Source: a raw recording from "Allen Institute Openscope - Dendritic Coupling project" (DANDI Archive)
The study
Awake, head-fixed mice, free to run on a wheel, watch Gabor-patch sequences or natural movies while a dual-beam two-photon mesoscope images two depths of visual cortex at once. Mice are habituated to the stimuli, whose patterns are violated in later sessions. The collection was made to ask whether coupling between apical dendrites and cell bodies depends on how well visual input matches predictions.

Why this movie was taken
It is one recording of many, not chosen for what it shows. Male mouse 631188 (Rbp4-Cre;Camk2a-tTA;Ai93, 141 days old), posteromedial visual area; layer 5 pyramidal neurons express GCaMP6f (brighter when calcium rises). Left: nominal 30 µm deep, aimed at apical dendrites. Right: nominal 300 µm, aimed at cell bodies. Contrast is fixed separately per panel; bright cells can ghost in the other panel. Natural movies run in their habitual forward direction: 'flower' 0.7-9.7 and 10.7-19.7 s, 'worms' 20.7-29.8 and 30.8-39.8 s, 'flower' from 40.8 s to the end, with 1 s blanks between. Mean running speed was 24-50 cm/s. The 44.41 s excerpt has 160 frames, about 0.28 s apart, each averaging three raw frames (10.7 Hz), motion-corrected and denoised by the authors. Scale not recorded.

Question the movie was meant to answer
How does calcium activity in each plane vary over time, and does it relate to the movies, the blanks or activity in the other plane?

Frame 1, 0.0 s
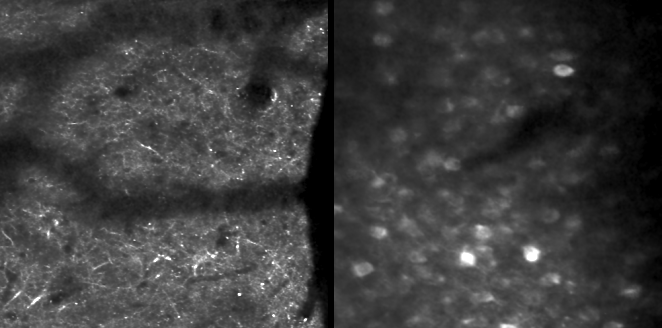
Layer 5 pyramidal neurons in a higher visual area are being read out at two points along their height. Each cell body sends an apical dendrite toward the pia, where its tuft branches in layer 1. In other work, tufts receive much of the long-range feedback thought to carry predictions, while basal dendrites collect more local and feedforward input. Back-propagating spikes and dendritic calcium spikes can link the compartments. GCaMP6f reports the resulting calcium rises, which fade over hundreds of milliseconds. The recording tests whether the two planes' activity follows the familiar movies, the blanks or each other.

The first movie is due at 0.7 s, so this is a pre-stimulus moment in a running mouse (about 39 cm/s on average over the first two seconds). The superficial plane is a dense neuropil of fine processes and bright puncta, with a few longer dendritic segments standing out; the dark bands crossing it are probably pial vessels and their shadows. In the deep plane, many somata are dim, some with the dark centre left by a GCaMP-poor nucleus. Two neighbouring somata are far brighter and filled throughout, which could mean high calcium or heavy, nucleus-filling expression. One frame cannot separate these, nor show which tuft branches belong to which somata.

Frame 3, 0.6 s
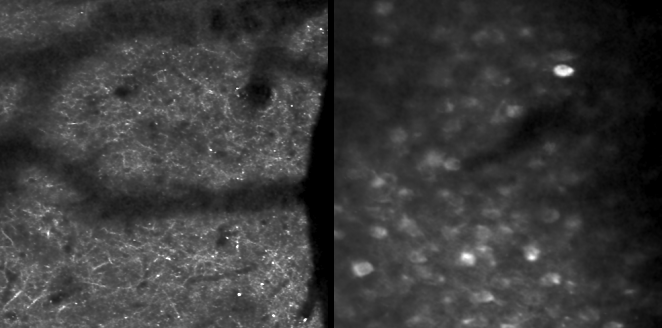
Before the flower movie begins, calcium is falling in some layer 5 neurons and rising in others, so none of this is a response to the clip's onset. It could be ongoing activity, or the tail of a response to whatever was on the screen before: blanks last 1 s, so a preceding clip, if there was one, would have ended about 0.3 s before this excerpt. The two brightest somata dim within 0.6 s, one losing about half its excess brightness by 0.3 s and the other only about a quarter. That favours high calcium over heavy expression for much of their initial brightness, though both remain brighter than most neighbours. The decay suits GCaMP6f after a burst of spikes has ended. Meanwhile, the isolated soma beyond the vessel shadow brightens by 0.3 s and stays bright, and another at the opposite side of the field rises more modestly, so these cells probably fired again.

In the superficial plane, several bright dendritic segments also fade: one has largely gone by 0.3 s, while others below the large vessel dim mainly afterwards. Their calcium events are ending over the same interval as those in the two somata, but this overlap does not show that they belong to the same neurons.

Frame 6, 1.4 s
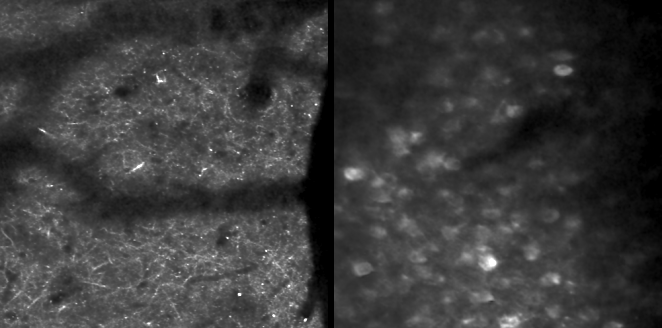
Soon after the flower movie starts at 0.7 s, a new, sparse set of layer 5 neurons becomes active while the cells that fired before it fall silent. The isolated soma beyond the vessel shadow and the earlier bright somata keep dimming as their calcium is cleared. Beside one of them, a different soma has brightened by 1.1 s and becomes the brightest by 1.4 s. A soma at the field's edge and a small cluster nearby rise mainly in the last step, probably after bursts of spikes.

In the superficial plane, several short dendritic segments, faint or unseen at 0.8 s, light up over the same interval, most strongly at 1.4 s. Being thin and not at matching positions to the brightening somata, they are unlikely to be ghosts. Back-propagating spikes or local dendritic calcium spikes could produce them.

The timing in both planes fits a response to movie onset, but cells were already switching during the blank; the repeats at 10.7 and 40.8 s will test this.

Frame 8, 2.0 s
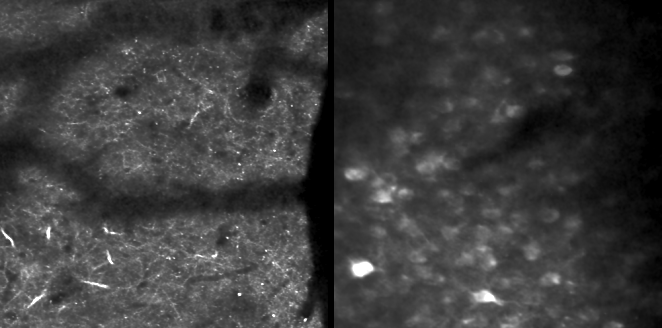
A new group of layer 5 neurons fires as the last one falls silent, and this time a whole patch of tuft is active with them. One soma, a dim ring with a dark nucleus at 1.4 s, brightens slightly by 1.7 s and is by far the brightest at 2.0 s, probably after a strong burst. A second soma, lower in the field, and one in a small group rise almost entirely in the last step, while the cell that peaked at 1.4 s has mostly faded by 1.7 s.

In the superficial plane, the earlier dendritic segments fade while at least six others brighten together below the large vessel, some starting by 1.7 s. Several lie near the brightest soma's position in the field and share its time course, so they could be sister branches of its tuft, invaded by back-propagating spikes or a dendritic calcium spike. Because a second strongly active soma rises in the same step, the patch may mix the tufts of two or more neurons. Neither parentage nor the direction of spread is resolved at 0.28 s per frame.

This comes over a second into the clip, so movie content or ongoing activity fits better than a simple onset response.

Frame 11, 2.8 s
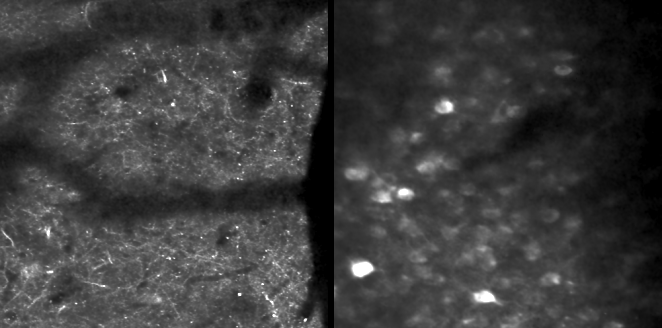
The active set turns over again about two seconds into the flower clip, and the tuft patch separates into parts that follow different cells. Some branches below the large vessel peak at 2.0 s with the brightest soma and have mostly faded by 2.8 s, although one is still bright. Others keep rising to 2.2 s, as does the second active soma lower in the field, which suggests that at least two tufts overlap here. The brightest soma outlasts its likely branches: its unsaturated margin still brightens until 2.5 s, so the mismatch is not just display saturation. In layer 5 cells of primary visual cortex, calcium events rise and decay more slowly in somata than in dendrites (PMC6974354), which could explain this; continued somatic spiking that does not engage the tuft could too.

Two other layer 5 neurons fire later: one soma, barely visible at 2.2 s, and another in the small cluster both rise sharply at 2.5 s and brighten further by 2.8 s, as expected for bursts. Separate dendritic segments above and below the large vessel light up mainly at 2.5 s too. Their scatter suggests several neurons, but none can be matched to a soma. This staggered recruitment, without any movie cut to a blank, fits responses to clip content or ongoing activity.

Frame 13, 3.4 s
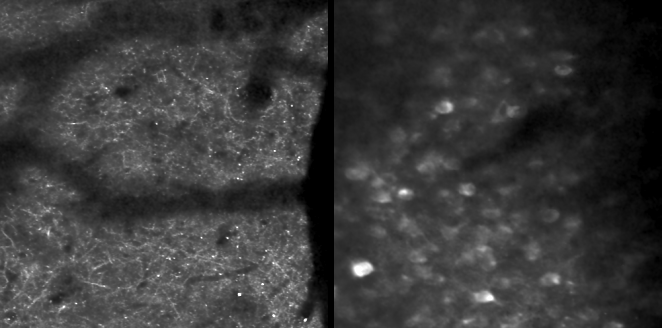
Decay now dominates both planes: most of the layer 5 neurons active at 2.8 s have stopped firing or slowed, and GCaMP6f is following their calcium back down. The two somata that rose at 2.5 s dim progressively, as do the small cluster and its neighbours. The brightest soma, uniformly white until 3.1 s, shows internal shading at 3.4 s, which supports the earlier caution that saturation hid part of its decay.

The bright dendritic segments fall faster. Those below the large vessel mostly fade by 3.1 s, and a pair above it lingers until then but is nearly gone by 3.4 s. Faster clearance in thin processes would explain this, though different firing histories could too.

One soma runs against the trend, emerging at 3.1 s and brightening further by 3.4 s, so it probably began firing mid-clip. No comparably bright new tuft segment appears with it, but its tuft may lie outside the imaged plane or stay too dim to detect, so this does not demonstrate uncoupling.

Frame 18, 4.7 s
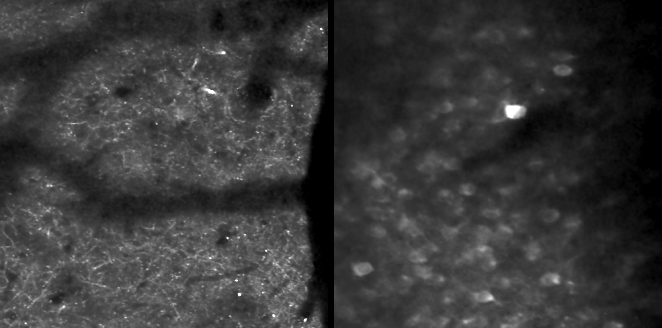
One strong event breaks the quiet that followed the earlier decay: a layer 5 neuron beside the deep vessel shadow, a dim soma with a dark nucleus until 4.2 s, brightens at 4.5 s and is the brightest at 4.7 s, probably after a sustained burst. The earlier brightest soma is still clearing calcium, while most others near it had faded by 3.9 s.

Above the large vessel, a thick dendritic segment, just detectable at 4.2 s, flares at 4.5 s, and two more segments nearby strengthen by 4.7 s. They are too offset from the active soma to be its ghost. They could be its tuft branches, but the slight lead is too small to show that the event began in the tuft.

Earlier, a curved dendrite peaked at 3.9 s, as did a faint soma at the deep field's edge, far from its position. Such chance overlaps show why single coincidences cannot establish coupling. All this falls mid-clip.

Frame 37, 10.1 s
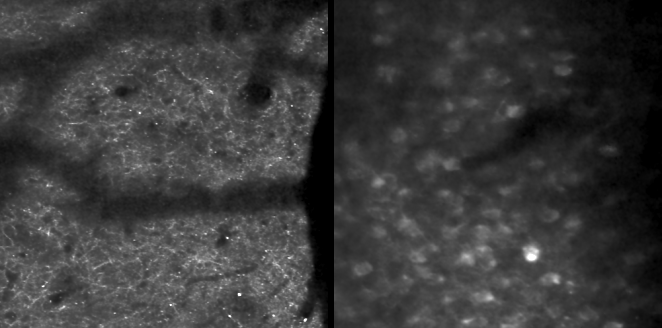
Layer 5 neurons take turns firing through the rest of the flower clip, and two become active around the change to blank. The isolated soma beyond the vessel shadow flares at 5.0-5.3 s and is near its earlier level by 6.4 s, whereas the soma beside the shadow stays bright, with a small second rise at 6.1-6.4 s, and takes until about 9 s to dim. The same indicator can therefore fall quickly here, so the slower cell probably kept spiking. Other somata follow: at least two at 6.1-6.7 s, including a field-edge neuron, then one at 7.0 s and one at 8.4 s.

The tuft segments flaring at 4.7 s have nearly gone by 5.6 s. A row of bright puncta lights up below the large vessel at 6.4 s, together with the field-edge soma, and fades by 7.3 s. The somata of 7.0 and 8.4 s have no comparably bright tuft partner, though theirs may lie outside the imaged plane.

The two cells active around clip offset are the pair that were brightest in the opening blank. One rises at 9.2 s, about half a second before the clip ends; the other is only slightly raised at 9.8 s, just after offset, and flares at 10.1 s. The second fits an offset response, but the first cannot have been triggered by it.

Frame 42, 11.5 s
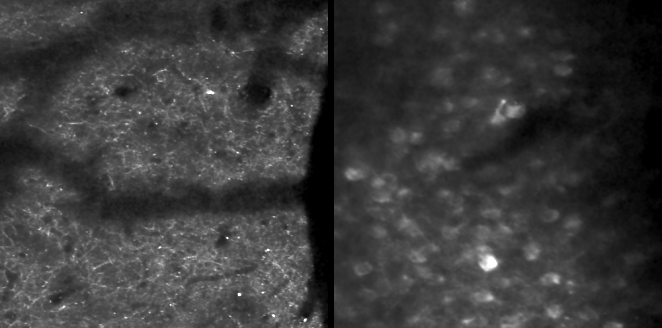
Layer 5 activity restarts in both planes soon after the flower clip begins again at 10.7 s, and it restarts with some of the same cells. The neuron active during the blank was already losing calcium by 10.6 s, before the restart, and is a dim ring by 10.9 s. At that point both planes are quiet. One soma in the lower cluster then jumps to full brightness at 11.2 s and stays there; it is the cell that fired 0.4-0.7 s into the first showing. The field-edge soma that followed it then also rises again, mainly at 11.5 s, together with a triangular soma with a short process beside the vessel shadow, probably after bursts.

In the superficial plane, a short dendritic segment near the penetrating vessel, at the place where the thick one flared at 4.7 s, brightens at 11.2-11.5 s with a few fainter ones. Their positions argue against ghosts, but no branch can be assigned to a soma.

The return of the same neurons at nearly the same delay points to a response to this clip, either to its onset or to its first images. One clip alone cannot separate those two.

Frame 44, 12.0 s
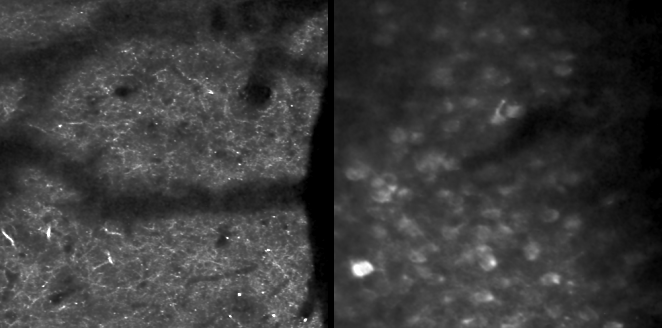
One layer 5 neuron fires strongly 1.3 s into the repeated flower clip, and a patch of tuft becomes active with it. Its soma, a dim ring at 11.5 s, brightens slightly by 11.7 s and is the brightest by 12.0 s. In the superficial plane, at least four thin branches below the large vessel, near that soma's position in the field, follow the same course: faint hints at 11.7 s, then a joint flare. Back-propagating spikes or a dendritic calcium spike in one tuft would explain this, though the order of the two compartments is unresolved.

This is the same soma that fired 1.3 s into the first clip, and the four branches are ones that flared with it then. The other segments of that earlier patch stay dark now, and so does the second soma that was active with them. The repeat therefore sorts the patch: these four branches probably belong to this neuron or to one firing with it, and the rest to another. Both the coupling and a response locked to clip content gain support.

Meanwhile the soma that fired at 11.2 s has dimmed to a ring with one bright spot, and the field-edge soma, triangular soma and segment near the penetrating vessel also fade as their calcium clears.

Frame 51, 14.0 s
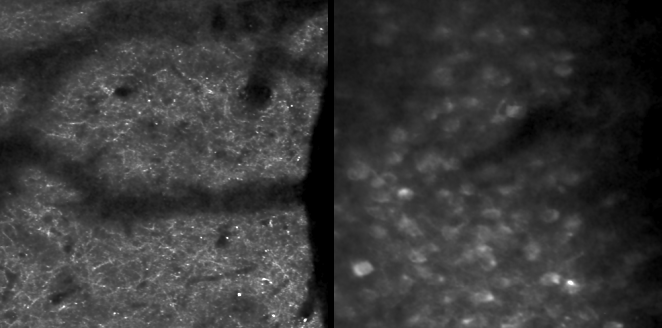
The paired event ends in the same order as in the first clip, but now the soma visibly fires again without its tuft. The tuft branches below the large vessel are nearly at baseline by 12.6 s. The soma is brightest at 12.0-12.3 s and dims by 12.8 s, then rises once more at 13.1 s, 2.4 s into the clip, before declining through 14.0 s. The branches show no second rise. Faster dendritic kinetics may account for part of the mismatch, but a later, weaker somatic burst that fails to reach the tuft accounts for the rest. In primary visual cortex about 40% of layer 5 somatic transients are lost before the distal tuft (PMC6974354). If the branches belong to another neuron, the second burst would say nothing about coupling.

Meanwhile, other layer 5 neurons take their turns. A soma at the field's edge and another away from the cluster brighten by 12.3 s and fade mostly between 12.8 and 13.4 s. A dendritic segment just above the large vessel flares at 12.3 s and is nearly gone by 12.8 s, with no identifiable parent soma. A soma beside the cluster, dim at 12.8 s, jumps to its peak at 13.1 s and fades from 13.4 s, suggesting a brief burst; it also fired 2.1 s into the first clip. At 14.0 s a different soma flares as a short tuft segment brightens, but one coincidence cannot link them.

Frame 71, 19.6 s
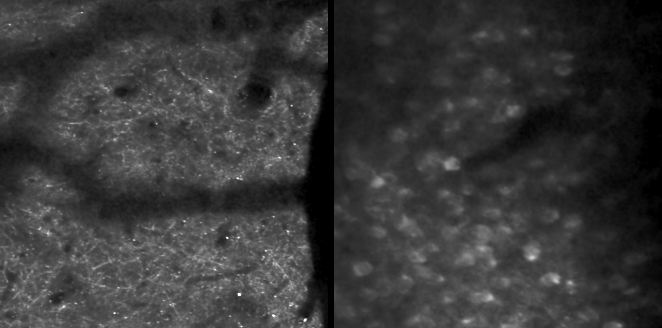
Layer 5 neurons keep taking turns firing through the rest of the second flower clip, and several that fired late in the first one return. The soma beside the vessel shadow rises at 15.1-15.4 s and peaks at 15.6 s, then dims through 17.6 s. The thick segment above the large vessel and its two neighbours, which flared with this soma at 4.7 s, brighten weakly with it again, so a second soma and set of tuft segments has now been active together twice.

At 16.2 s a field-edge neuron becomes active. A process beside its soma brightens first, peaking at 16.5 s, while the soma peaks at 16.8 s. Faster dendritic kinetics would give this order, as would an event starting in the dendrite, so the direction of spread is not shown. A row of tuft puncta below the large vessel lights up with it, as it did with the same soma at 6.4 s. The process also dims before the soma, and the row is nearly gone by 17.6 s.

Another soma fires at 17.0 s. The soma at the shadow's end brightens from 18.7 s and peaks at 19.0 s, close to its weaker event at the same stage of the first clip. At 19.6 s, close to the end of the clip, a soma farther below begins to rise.

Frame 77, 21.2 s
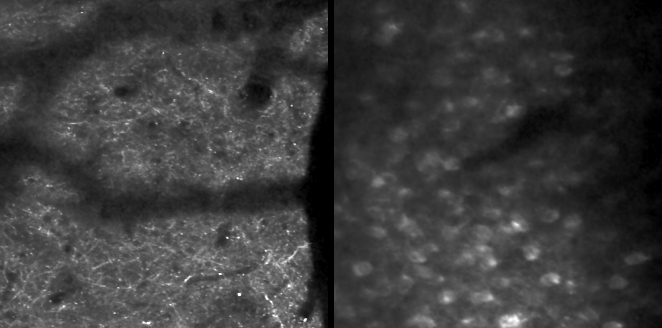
Two layer 5 neurons fire around the switch to blank, then both planes go quiet until the worms clip recruits a new set. At 19.8 s, in the first frame after clip offset, two somata below the vessel shadow are the brightest. They are the same two that were bright in the opening blank and around the end of the first flower showing. Both had begun a small rise at 19.6 s, but most of the increase comes at 19.8 s. Their return suggests that clip offset, or the last images of the flower clip, drives them. They decay over the next second as GCaMP6f reports calcium clearing.

The worms clip starts at 20.7 s, yet little is active at 20.9 s. By 21.2 s several somata flare, one at the field's lower edge and one in the cluster most strongly, while beaded dendrites light up below the large vessel. Part of the beaded dendrite also lit at 2.5 s without that edge soma. A curved thin segment and another at the field's edge had lit with the edge soma at 1.1 s, so these are better candidates for its tuft. Activation along whole stretches fits back-propagating spikes or dendritic calcium spikes better than isolated synaptic inputs.

New firing follows the start of this clip too, but mostly in neurons other than those the flower clip recruits. That argues for responses to each clip's first images rather than a general onset signal.

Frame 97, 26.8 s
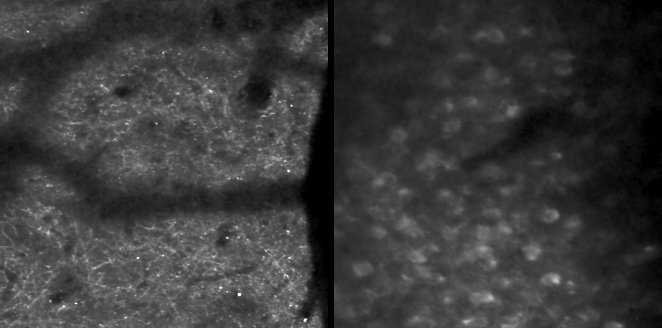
Layer 5 activity thins out after the worms clip's opening burst, leaving a few neurons firing in turn. The beaded dendrites and most of the bright somata of 21.2-21.5 s have faded by 22.1 s.

At 21.8 s a soma left of the vessel shadow flares while a long dendrite above the large vessel brightens along much of its length, with a second segment nearer the pial edge of that region. The dendrite is slightly raised at 21.5 s, as is the soma. They lie at similar positions in their fields, and both are near baseline by 22.6 s, so they could belong to one neuron. The thin, extended shape is unlike a somatic ghost, which here is a faint, blurred patch at the soma's own position.

Two cluster somata rise from 23.2 s and peak together at 23.5 s; one of them had a weaker rise at 22.1 s, so it probably fired two bursts. At 24.9 s scattered tuft segments flare without a comparably bright soma, although a cell at the deep field's corner rises weakly at 25.1 s; other parents may lie outside the deep plane. A soma near the field's far side flares at 26.3 s, with two short segments in the superficial plane, and is mostly dim by 26.8 s. With no blank nearby, content or ongoing activity could drive these later events.

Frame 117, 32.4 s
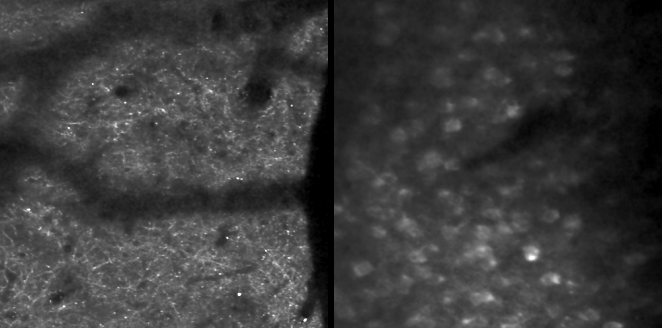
Layer 5 activity builds late in the first worms clip, mostly in the tuft, then switches to a few cluster somata around offset before the repeat brings back some early cells. At 27.4 s a long dendrite below the large vessel lights up along its length and fades by 27.9 s; cluster somata are active from 27.1 s, but no link is shown. A row of segments near the lower edge flares briefly at 28.5 s. A different set just below the large vessel jumps up at 29.0 s and holds its brightness until 29.6 s. Such a plateau fits sustained or repeated dendritic calcium spikes, and no soma in the deep plane shares its course, so its parent is probably out of plane.

At 29.9 s, in the first frame after offset, three or four cluster somata brighten, including weak rises in the two that fired at the end of both flower showings. By 30.4 s these and the dendrites have largely faded.

The repeat starts at 30.8 s. At 31.3 s the cluster soma that fired 0.5 s into the first showing returns. At 31.8 s the soma left of the vessel shadow and its long dendrite light up together again, 1.0 s into the clip as before. The beaded dendrites of 21.2 s stay dark, and so does the field-edge soma that flared with them. By 32.4 s a soma beside the cluster fires instead.

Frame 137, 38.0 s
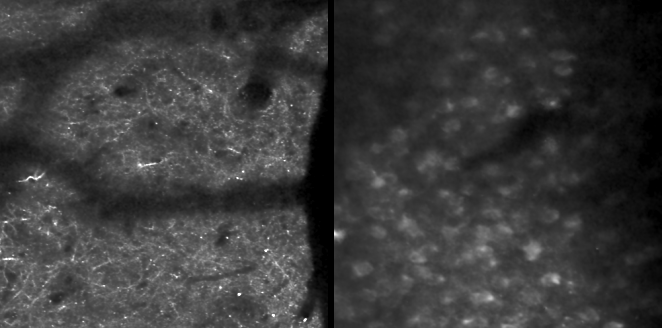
Layer 5 activity falls to a lull midway through the repeated worms clip, then returns, most strikingly in the tuft. By 33.2 s the soma beside the cluster is brighter still, as it was at nearly the same point of the first showing. Another at the shadow's end flares, and two separate dendritic segments light up above the large vessel. These fade by 34.4-35.2 s, and both planes stay quiet through 36.0 s. The mouse averages about 50 cm/s through this lull, its fastest running, so running alone does not drive these cells.

At 36.6 s a curved dendrite above the large vessel lights up along its length and is gone by 37.1 s. The soma beside the cluster rises in the same step, but its outline is broader and more angular than at 33.2 s, so two overlapping neurons may have taken turns. At 37.4-37.7 s the field-edge neuron with the process brightens weakly, again with the row of puncta below the large vessel. By 38.0 s several dendritic stretches flare on both sides of that vessel, with one soma at the deep field's edge. The segment at the superficial field's edge was already bright at 37.1 s, before that soma, so simple pairing is unsupported.

The quiet around 35.2 s contrasts with the tuft segments at 24.9 s in the first showing, so tuft activity this far into the clip is not strictly locked to content.

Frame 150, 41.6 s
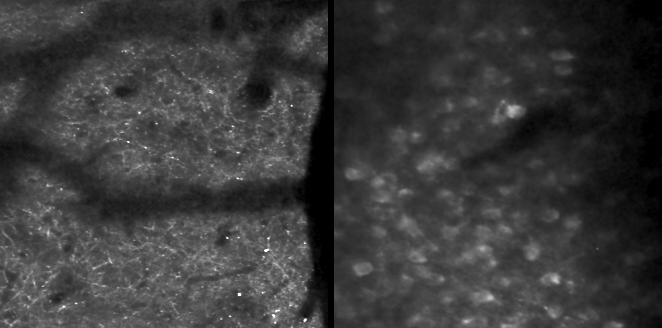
Layer 5 activity drains away as the worms clip ends, then two short episodes follow, one at offset and one when the flower clip returns. The tuft stretches bright at 38.0 s mostly fade, and a last curved segment is gone by 38.8 s. At 39.7 s, just before clip offset, a soma beyond the vessel shadow flares. It is not the isolated soma seen earlier, which stays dark, but its close neighbour. A short dendrite lights up in the superficial field's corner, far from that soma's position.

At 39.9 s, in the first frame after offset, three cluster somata brighten and are nearly gone by 40.5 s. Two of them also fired at the end of both flower showings, and one of these has risen at no other time since the first frames. Because it fires after either clip, a response to the screen going blank explains it better than clip content, although in the first showing it began half a second too early.

Flower restarts at 40.8 s. By 41.3 s the field-edge soma and one near the lower edge have risen, as they did in the previous showing. At 41.6 s the soma beside the shadow, with its angular neighbour, is brightest, the same pair at the same 0.8 s delay as before. Short segments and puncta, not long branches, brighten in the superficial plane at 41.3 s, so tuft involvement is uncertain.

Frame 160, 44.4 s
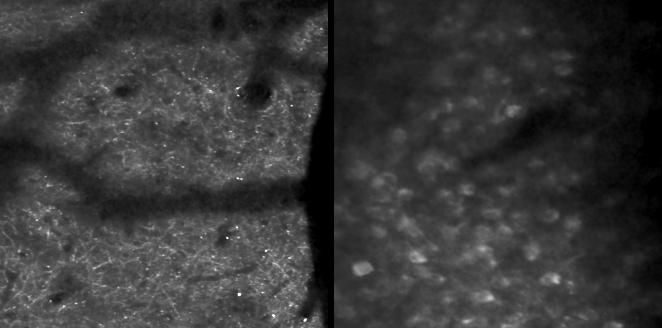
A layer 5 neuron fires strongly early in the third flower showing, and a patch of tuft joins it, probably through back-propagating spikes or a dendritic calcium spike. Between 41.6 and 41.9 s its dim soma flares and four branches light up below the large vessel; a short process is lit too. Soma and branches are the ones active 1.3 s into both earlier showings, here at 1.1 s. Three joint events, and none in the worms clips, strongly favour clip-locked firing and a real link between these structures, although the direction of spread is unproven and a partner cell cannot be excluded.

The branches largely fade by 42.5 s. The soma stays bright and rises slightly again at 43.0 s, 2.2 s into the clip, when the branches are no brighter, then nears its starting level by 44.4 s. A late somatic burst with little tuft involvement also came in the second showing, so slower somatic clearance is not the only reason the soma outlasts its tuft.

A cluster soma that fired later in the earlier flower showings peaks at 41.9 s, about a second early, so not every cell keeps the same delay. Another soma fires briefly at 43.9 s without comparably bright tuft branches, so coupling is not evident for every somatic event.

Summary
Layer 5 pyramidal neurons send apical dendrites to tufts near the pia, so spikes or dendritic calcium spikes can raise calcium at both depths. GCaMP6f shows sparse, shifting activity here: a few somata flare at a time, and most fade within one to two seconds. Cells were already switching before the first clip (0.0-0.6 s). New cells fired soon after each clip start (1.1, 11.2, 21.2, 31.3 and 41.3 s), but flower and worms recruited mostly different neurons, and several returned when their clip was repeated. Turn-taking continued mid-clip, with lulls as at 26.8 and 35.2 s.

One soma stood out, flaring at 2.0, 12.0 and 41.9 s with the same four branches below the large vessel. Further segments at 2.0-2.5 s followed a second soma and did not return. The branches faded before the soma each time, and in the second showing the soma clearly fired again (13.1 s) without them.

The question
Yes for the movies, partly for the blanks and the other plane. Activity followed clip content: the time courses of active somata correlated at 0.43 between the two full flower showings and 0.30 between the worms showings, but at most 0.08 between different clips. Tuft segments did so more weakly (0.26 and 0.13, against at most 0.06). Each clip was repeated only a few times, and delays varied by up to about a second in some cells. Running speed, 24-50 cm/s throughout, did not track activity in either plane.

Blanks did not raise activity generally, but a small group of cluster somata fired at or near clip ends (9.2-10.1, 19.6-19.8, weakly 29.9, and 39.9 s) after both clips. A response to offset is likely, though one cell began before the first offset and both were rising at 19.6 s.

The planes were linked in several recurring pairs: the flower soma and its four branches (three times), the soma left of the vessel shadow and a long dendrite (21.8, 31.8 s), the soma beside the shadow and three segments (4.7, 15.4-15.6 s), and a field-edge soma and a row of puncta (6.4, 16.8, weakly 37.7 s). Yet somata also flared without visible tuft partners (7.0, 8.4, 43.9 s), and tuft segments without a matching soma (24.9, 29.0-29.6 s). Bright somata leave a faint, blurred ghost in the superficial plane, but the paired branches are thin and lie elsewhere. No dendrite was traced to its soma, so coupling is strongly suggested, not proven.

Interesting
1. One neuron and four tuft branches respond to a specific moment of the flower clip, 1.1-1.3 s in. Confidence is high for the timing and the repeated pairing, moderate that the branches belong to this soma. Many repeats with shuffled or shifted clips would test the tuning; a z-stack or single-cell fill would test parentage.

2. Tuft calcium ends before somatic calcium (2.0-2.8, 12.0-13.4, 41.9-43.3 s). Somatic calcium events are slower than dendritic ones in layer 5 of primary visual cortex (PMC6974354), but the second somatic rise at 13.1 s, and a slighter one at 43.0 s, had no counterpart in the branches. This fits the finding there that about 40% of somatic transients are lost before the tuft, while only 1.4% of tuft events lack a somatic one. Confidence is fairly high for the order, moderate for the cause. Fast, unsaturated imaging of a traced cell with electrical recording of its soma would separate these.

3. A few cluster somata may signal the end of a movie. One of them, after the opening frames, rose only around the four clip ends. Confidence is moderate: there are four offsets, one with a weak rise and one with an early one. Clips cut at random times would separate offset from the last images and from learned timing of the 9 s clips.

4. Beaded dendrites lit at the first worms start (21.2 s) but not at the repeat, and the field-edge soma active with them was silent at the repeat too. This looks like neurons skipping a trial rather than a change in tuft recruitment alone. Confidence is low with one comparison; more repeats would test it.

